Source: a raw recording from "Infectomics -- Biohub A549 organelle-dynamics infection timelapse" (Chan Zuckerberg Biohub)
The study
Live A549 human lung adenocarcinoma cells carrying fluorescent reporters are imaged over time on Mantis, a combined label-free and light-sheet microscope. With this marker, 81 fields each were filmed of uninfected cells (well B2), Dengue virus at MOI 5 (B3) and Zika virus at MOI 5 (B4).

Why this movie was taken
It is one field of the Dengue well in a systematic collection, not chosen for what it shows, and it may be uneventful. Left panel: fluorescence, green = CAAX-mScarlet (plasma membrane), magenta = H2B-IFP (nucleus). Right panel: label-free phase of the same field, one plane. No channel reports which cells are infected. 11 frames, 120 min apart, from 5 h to 25 h after infection (taking the archive's 'hours post perturbation' as the first frame); virus was added before filming. 0.260 µm per pixel. Fluorescence is a projection that may not span the cells' whole depth, reduced in size, with gamma 0.7 and fixed contrast; the brightest parts can saturate. Bleaching, drift and focus are uncorrected. Fields of one well can overlap, so they are not independent replicates.

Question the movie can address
Do the shape, membrane, nuclei or number of cells in a Dengue-exposed well change over these hours, and do they differ from uninfected cells?

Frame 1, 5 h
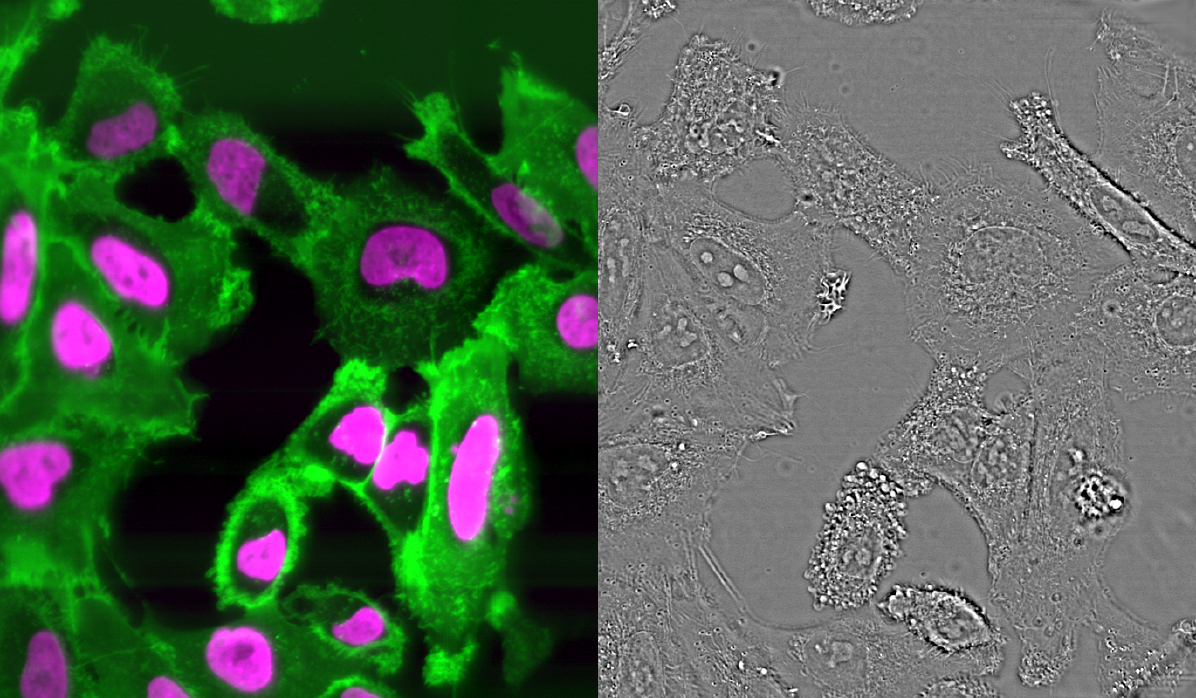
These A549 cells are epithelial cells of lung-cancer origin that spread, crawl and divide on their substrate. The lipid-modified CAAX tail anchors mScarlet mainly in the plasma membrane, while H2B-IFP sits in nucleosomes and reports chromatin. In other work, Dengue virus enters by endocytosis, its RNA is translated at the ER, and replication compartments form in remodelled ER membranes. Neither reporter marks that ER, so the movie can reveal only downstream effects on shape, surface, nuclei, division or survival.

At 5 h the cells look like an adherent, subconfluent interphase population. Most are thinly spread, with gaps to move into, and their membranes carry fine microvilli-like projections, ruffled margins and trailing fibres. Two neighbours press together along a bright shared membrane, where two plasma membranes lie side by side. Phase shows nucleoli in several intact nuclei, and I see no clear mitotic figure. Several nuclei are lobed or indented, and H2B brightness varies, probably through unequal reporter expression as well as DNA content.

One compact cell is already covered in rounded blebs in phase but keeps an intact, uncondensed nucleus, so it is probably contracting rather than dying. Another cell probably died before filming: a clump of refractile granules sits against the cell with the brightest H2B, with a few small, round H2B fragments beside that cell's intact nucleus, most like an apoptotic remnant. This early, progeny virus is unlikely to be abundant, and without an infection marker neither feature can be credited to Dengue.

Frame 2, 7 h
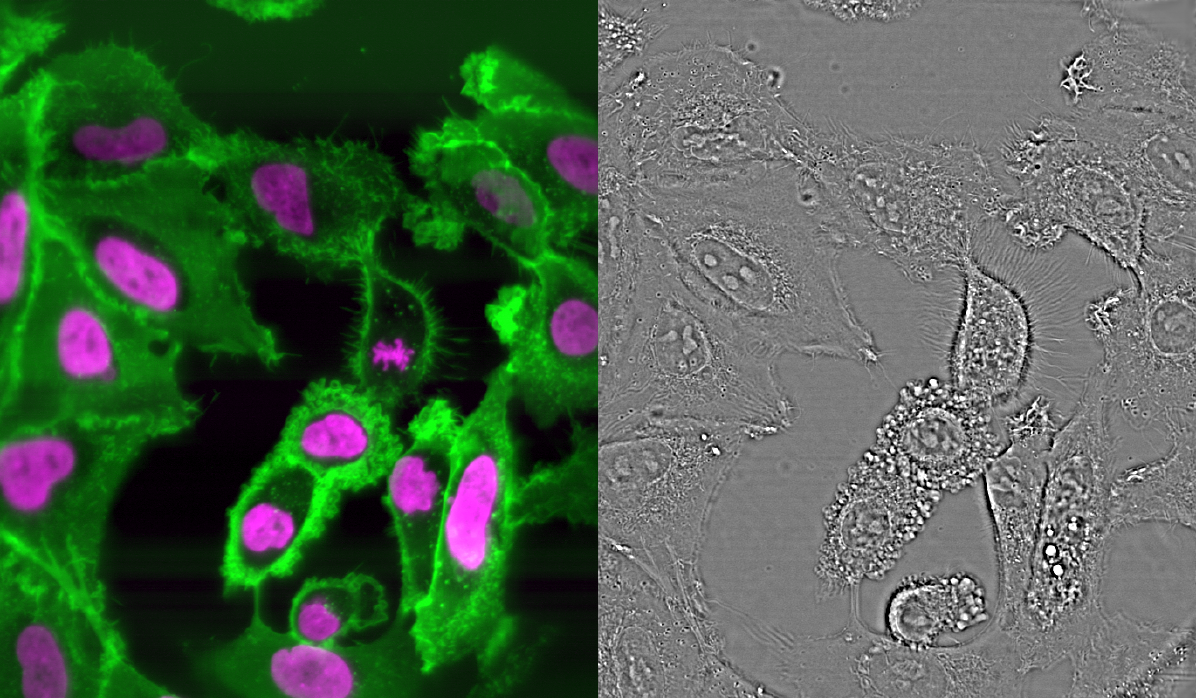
A cell has entered mitosis: its H2B is packed into a ragged cluster of chromosomes with projecting arms, most like prometaphase or early metaphase, and phase shows no nuclear outline. It is probably the broad, flat cell with the indented nucleus seen at 5 h, which occupied this spot. As it drew in, it left long retraction fibres over its former footprint; in other cells these keep a mitotic cell anchored and guide respreading. At least this cell, infected or not, can still start division.

Just below, the pair that shared a bright membrane has come apart. One partner has contracted against the compact cell and now carries rounded blebs like those its new neighbour already had. Both nuclei remain intact, with nucleoli, so this is not clear apoptosis; cortical contractility or weakened membrane-cortex attachment is more likely. The small cell beneath them has also rounded. Ordinary motility, stress or early infection could each contribute, and this field cannot separate them.

The cell with the brightest H2B has probably taken up the remnant that lay against it: the separate clump is gone, refractile granules and droplets now lie within its outline around the nucleus, and the H2B fragments have dwindled to faint specks. Airway epithelial cells can ingest apoptotic cells in other work [PMC7448217], but here the material could also lie on top of the cell.

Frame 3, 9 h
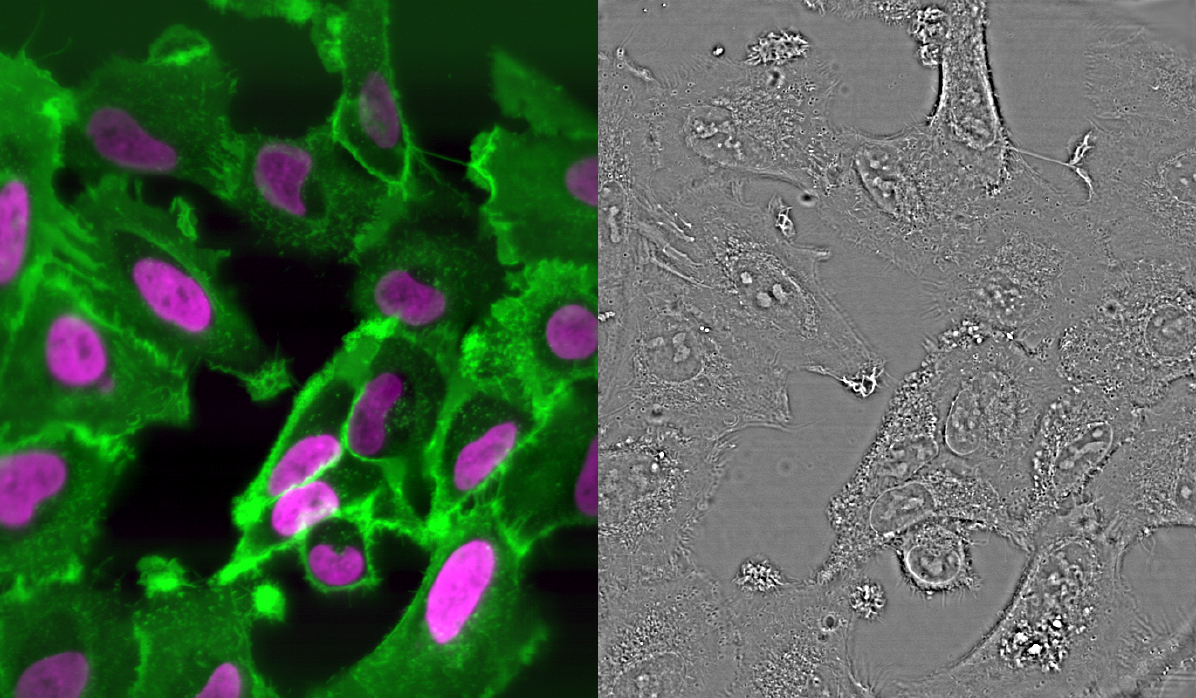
The dividing cell has most likely finished mitosis. Its condensed chromosomes are gone, and two interphase nuclei with similarly weak H2B lie near its former position, one above the other, in cells that are already spread. Anaphase and cytokinesis fell between frames, so this parentage is inferred. If it is right, chromosome segregation, nuclear reassembly and respreading all took under two hours.

The blebbing pair has recovered: both cells have flattened, lost most of their rounded protrusions and pressed together along a bright shared membrane. That reversal argues against death and favours a passing contractile episode. The small cell beneath them stays rounded, its nucleus notched beside CAAX puncta, probably endosomes or Golgi-derived vesicles.

A weakly labelled cell has apparently crawled away from the right-hand group, trailing a long fibre back toward its earlier place. Division, recovery and migration all continue, so I see no clear virus-induced damage, though any of these cells could be infected.

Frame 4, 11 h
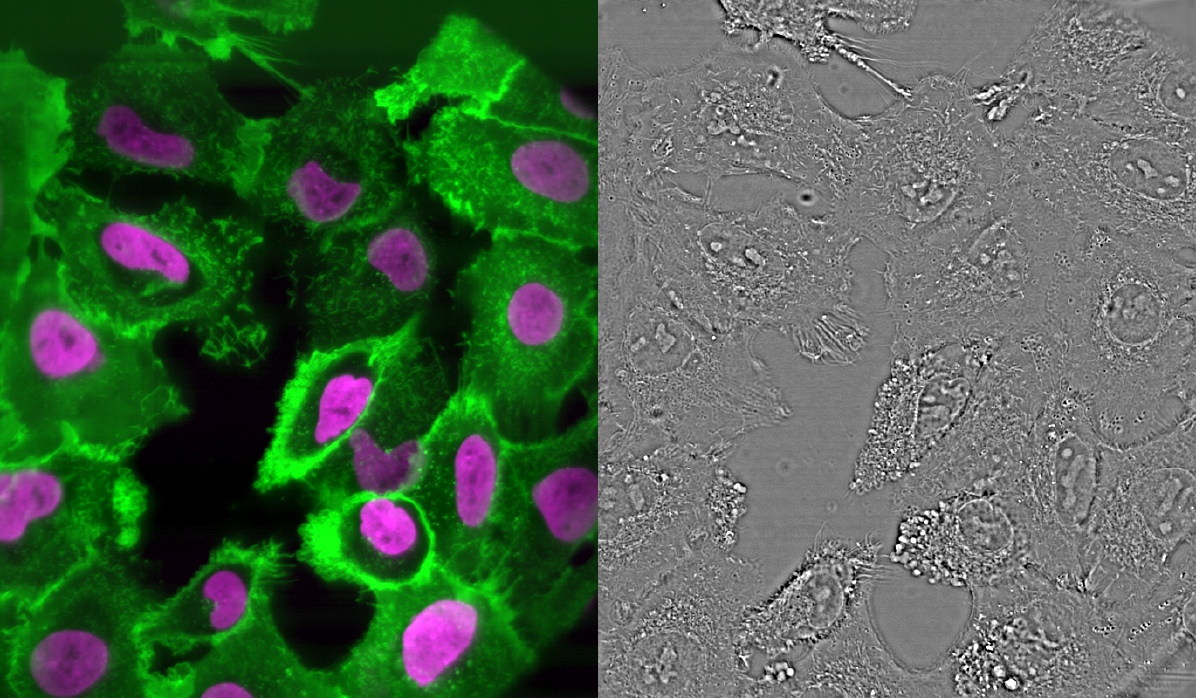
The cells are rearranging through contraction and crawling. The pair pressed together at 9 h has separated again: one partner most likely moved up and the other to the right, while the weakly labelled neighbour settled between them. That neighbour's nucleus is now bent into a deep V, probably as it deforms in the crowded space.

Both partners carry rounded CAAX protrusions, densest on the side facing the gap they left. This fits actomyosin pulling in the rear faster than surplus membrane is removed, though identities across two hours are inferred. Since blebbing has returned, "passing episode" at 9 h was too simple: it looks recurrent and reversible. Their nuclei remain intact, with no fragmentation.

The small rounded cell has probably respread and crawled down and left, keeping its notched nucleus and trailing fibres toward its old place, so its rounding was not terminal. The uppermost cell has largely left the field, its tail stretched behind. No mitosis is visible, and nothing here is specific to Dengue.

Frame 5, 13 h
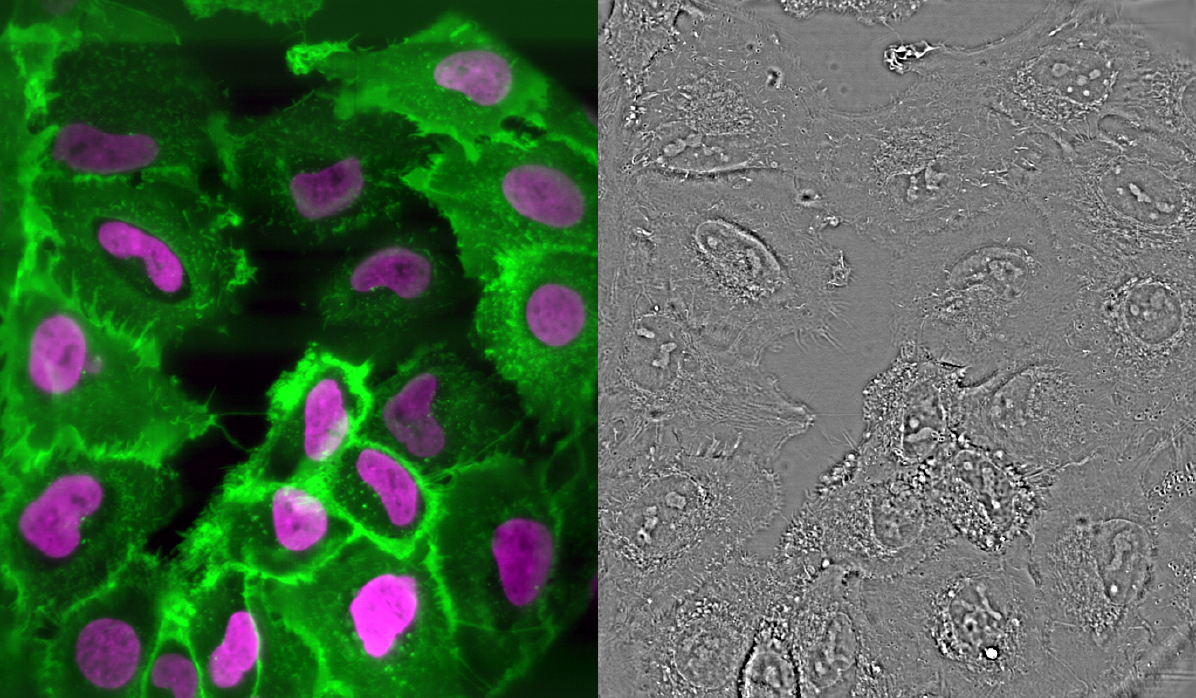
The scattered cells have drawn together again and are closing the bare gap. The blebbing cell beside the bent nucleus has most likely crawled left into it, and the elongated neighbour has followed. With the upper partner they form a tight trio joined by bright CAAX borders. CAAX signal overlies the facing ends of two nuclei, so their margins probably overlap. The space beneath is now covered, and thin membrane strands link the cell across the gap to the group. The large rounded protrusions have mostly given way to shorter, ruffled projections on free edges, again fitting reversible contraction.

The deep V-shaped nucleus has opened into a bent shape in a less crowded cell. Another nucleus above it is also notched, with CAAX puncta in both hollows. Crowding alone therefore looks insufficient; a centrosome-Golgi-endosome cluster may press there too.

No mitosis or nuclear fragmentation is visible. These cells still move and form contacts, with nothing attributable to Dengue.

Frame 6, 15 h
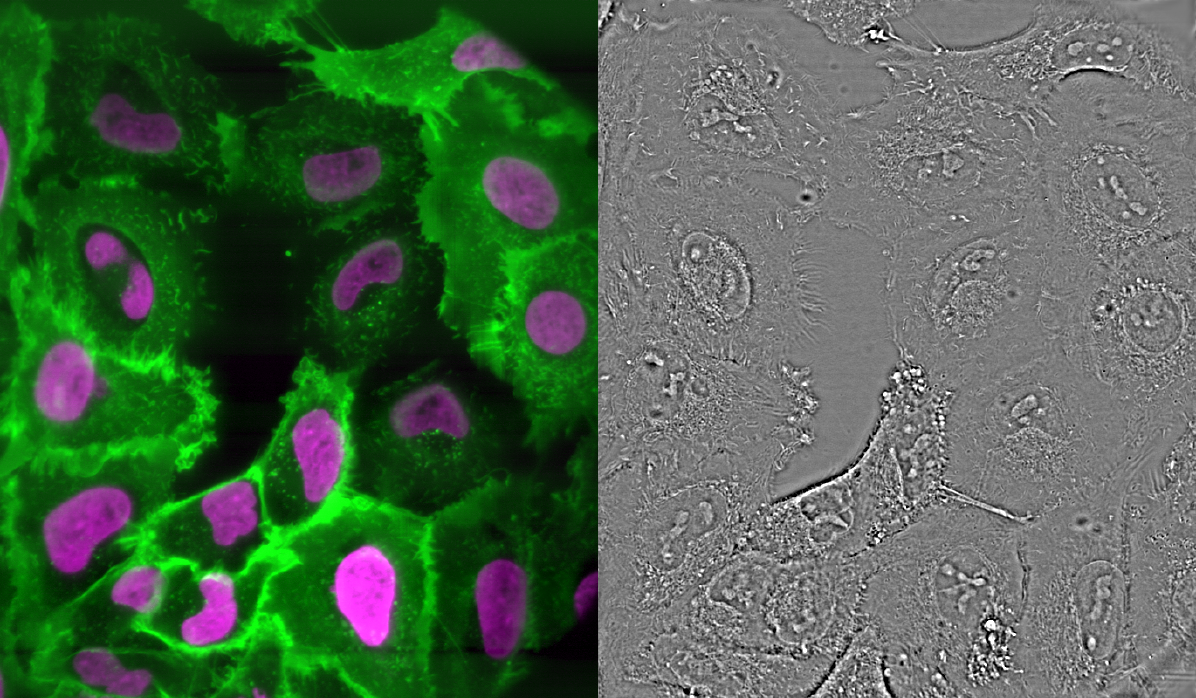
The cluster is rearranging by contraction, leaving the gap only partly closed. Two neighbours now border it with a smooth, concave membrane edge in place of the ruffled front at 13 h. In other epithelia such arcs form when actin cables pull between adhesion points, and tension like that probably acts here. The tight trio has broken up, and its cells cannot be matched securely to the neighbours packed below. Across the gap, the strand-linked cell has lost its pointed tip and strands and now has a blebby, ruffled margin.

The formerly V-shaped nucleus has changed orientation: its hollow faces a different way, but the CAAX puncta still lie within it. That strengthens the case for a juxtanuclear centrosome-Golgi-endosome cluster. At left, another nucleus is pinched into two lobes joined by fainter H2B; phase shows nucleoli and no condensed chromosomes, so this looks like deformation rather than division.

I see no clear mitosis or death, and nothing specific to Dengue.

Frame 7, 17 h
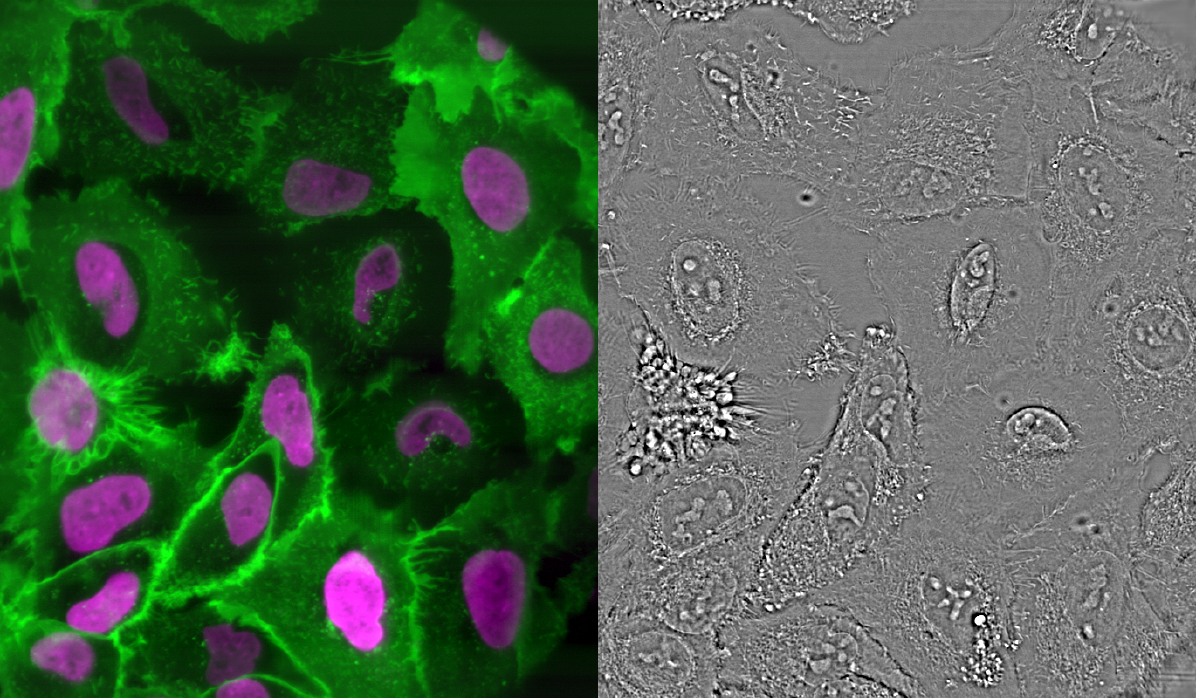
The cell across the gap has pulled in its broad front and become compact. CAAX-rich finger-like and rounded protrusions radiate around it, and phase shows a crowd of large blebs. Contraction probably left more membrane than the smaller cell could hold flat. Its H2B remains an intact, uncondensed oval, pale partly because CAAX overlies it, so neither apoptosis nor established mitosis is evident; recovery, mitotic entry or stress remain possible.

The two cells on the concave edge have probably elongated and slid alongside each other, replacing the arc with a straighter margin. One crumpled nucleus now looks smooth, as expected if local squeezing eased. The two-lobed nucleus at left is now one indented body, supporting deformation over division.

Two weakly labelled cells have smaller, sharply outlined curved nuclei, still with CAAX puncta in their hollows. Perinuclear crowding or cytoskeletal tension could do this; Dengue-remodelled ER could contribute, but neither reporter can show it.

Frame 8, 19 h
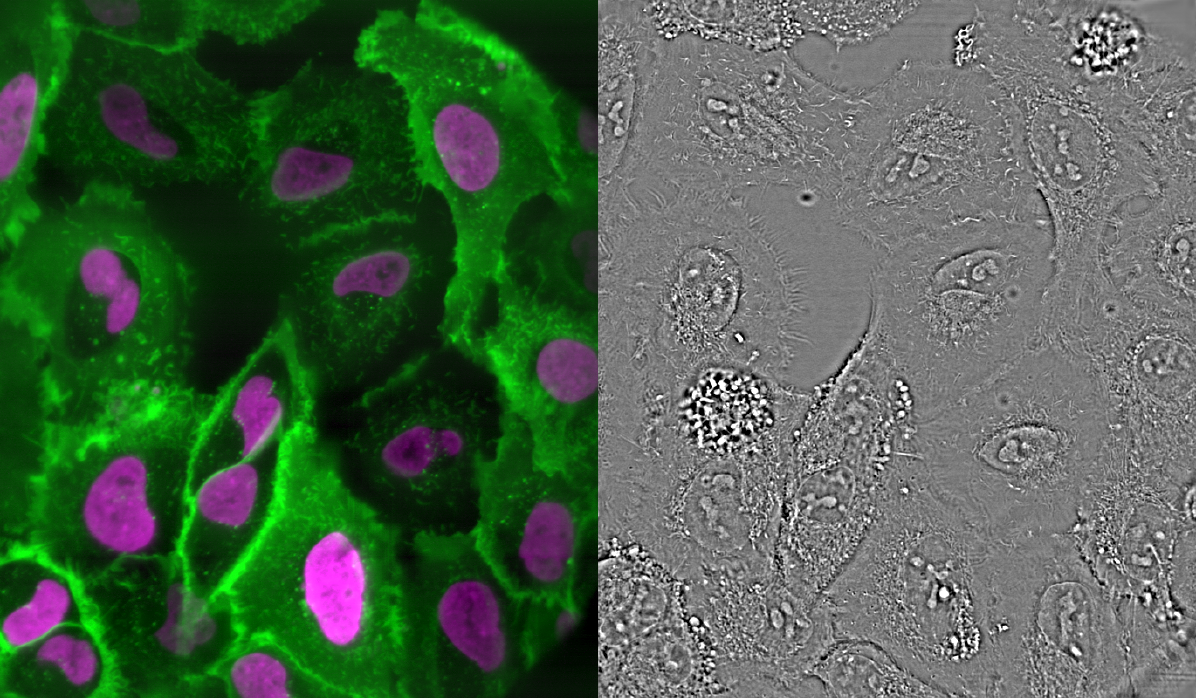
Two cells have probably died. The compact, blebbing cell beside the gap has most likely become a tight ball of coarse blebs in phase. Its intact oval nucleus is gone, leaving ragged CAAX membrane and a few faint, rounded H2B spots. A second such ball stands near the upper right, where at 17 h a cell still had an intact nucleus, partly cut off by the edge of the labelled area; here too only a cluster of small, round H2B spots remains. A mitotic cell would keep bright condensed chromosomes, so apoptosis with chromatin breakdown fits both better, although a ball lifting above the imaged depth could also lose H2B signal. Of the outcomes left open at 17 h, recovery and mitosis now look unlikely for the first cell.

Dengue can kill A549 cells in other work, where virus-induced death became prominent only by 48 h [PMC3817122]. Deaths at 19 h would be early on that schedule, uninfected cells can also die, and nothing here shows whether these two were infected.

The survivors keep rearranging: the elongated pair presses facing nuclei against a curved shared membrane. The left nucleus is again pinched into two lobes, and a weakly labelled nucleus now carries a round bud, suggesting continued nuclear deformation.

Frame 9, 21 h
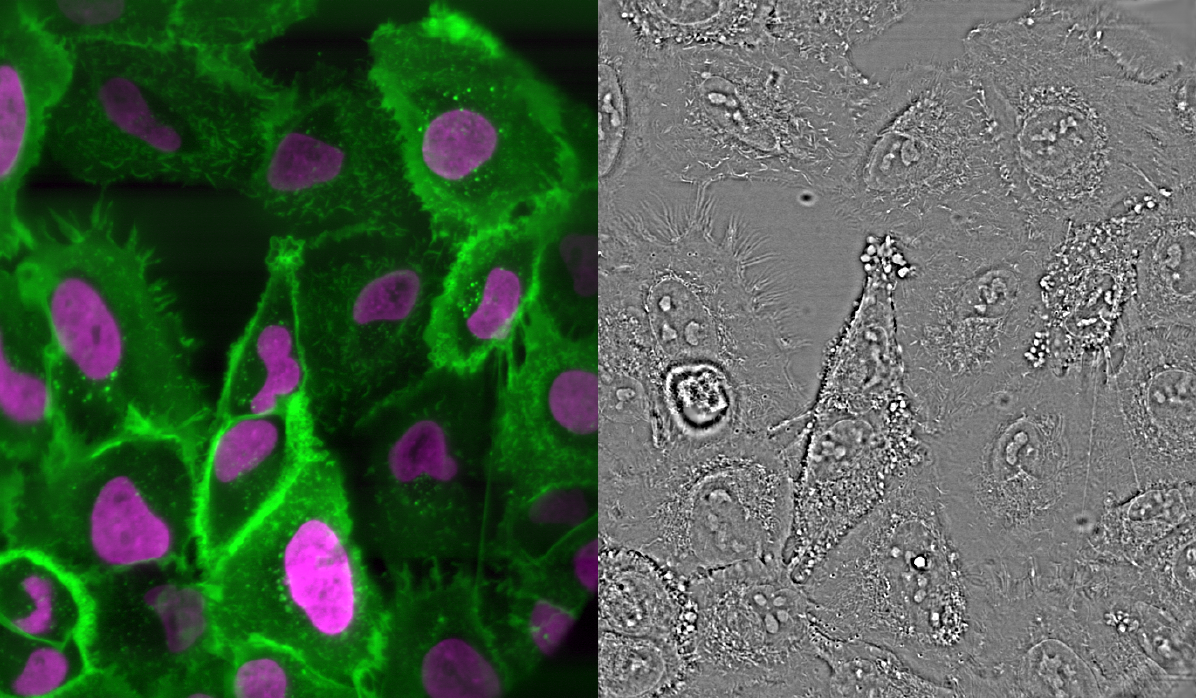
The first dead cell is now a corpse that its neighbours crawl around. Its coarse blebs have given way to a smaller, smooth, highly refractile body with no clear H2B or CAAX of its own, which argues further against mitosis or recovery. The second ball has gone and no respread cell is evident in its place, so it has probably detached.

The survivors still move vigorously. The upper cell of the elongated pair has pushed a narrow, bleb-tipped end into the gap, and its nucleus is squeezed into three lobes while its partner's stays smooth. A compact, blebbing cell at right trails fibres downward, so it probably crawled up from the lower group. The large cell above it has withdrawn its tail and spread, and its nucleus has rounded.

The budded nucleus has reabsorbed most of its bud. Where the two-lobed nucleus lay at left there is now a smooth oval one, but its outline is about 400 µm² against 250 µm² before; either the nucleus flattened as its cell spread or another cell moved in. The bud's recovery favours mechanical deformation over nuclear breakup. Nothing here identifies Dengue as the cause.

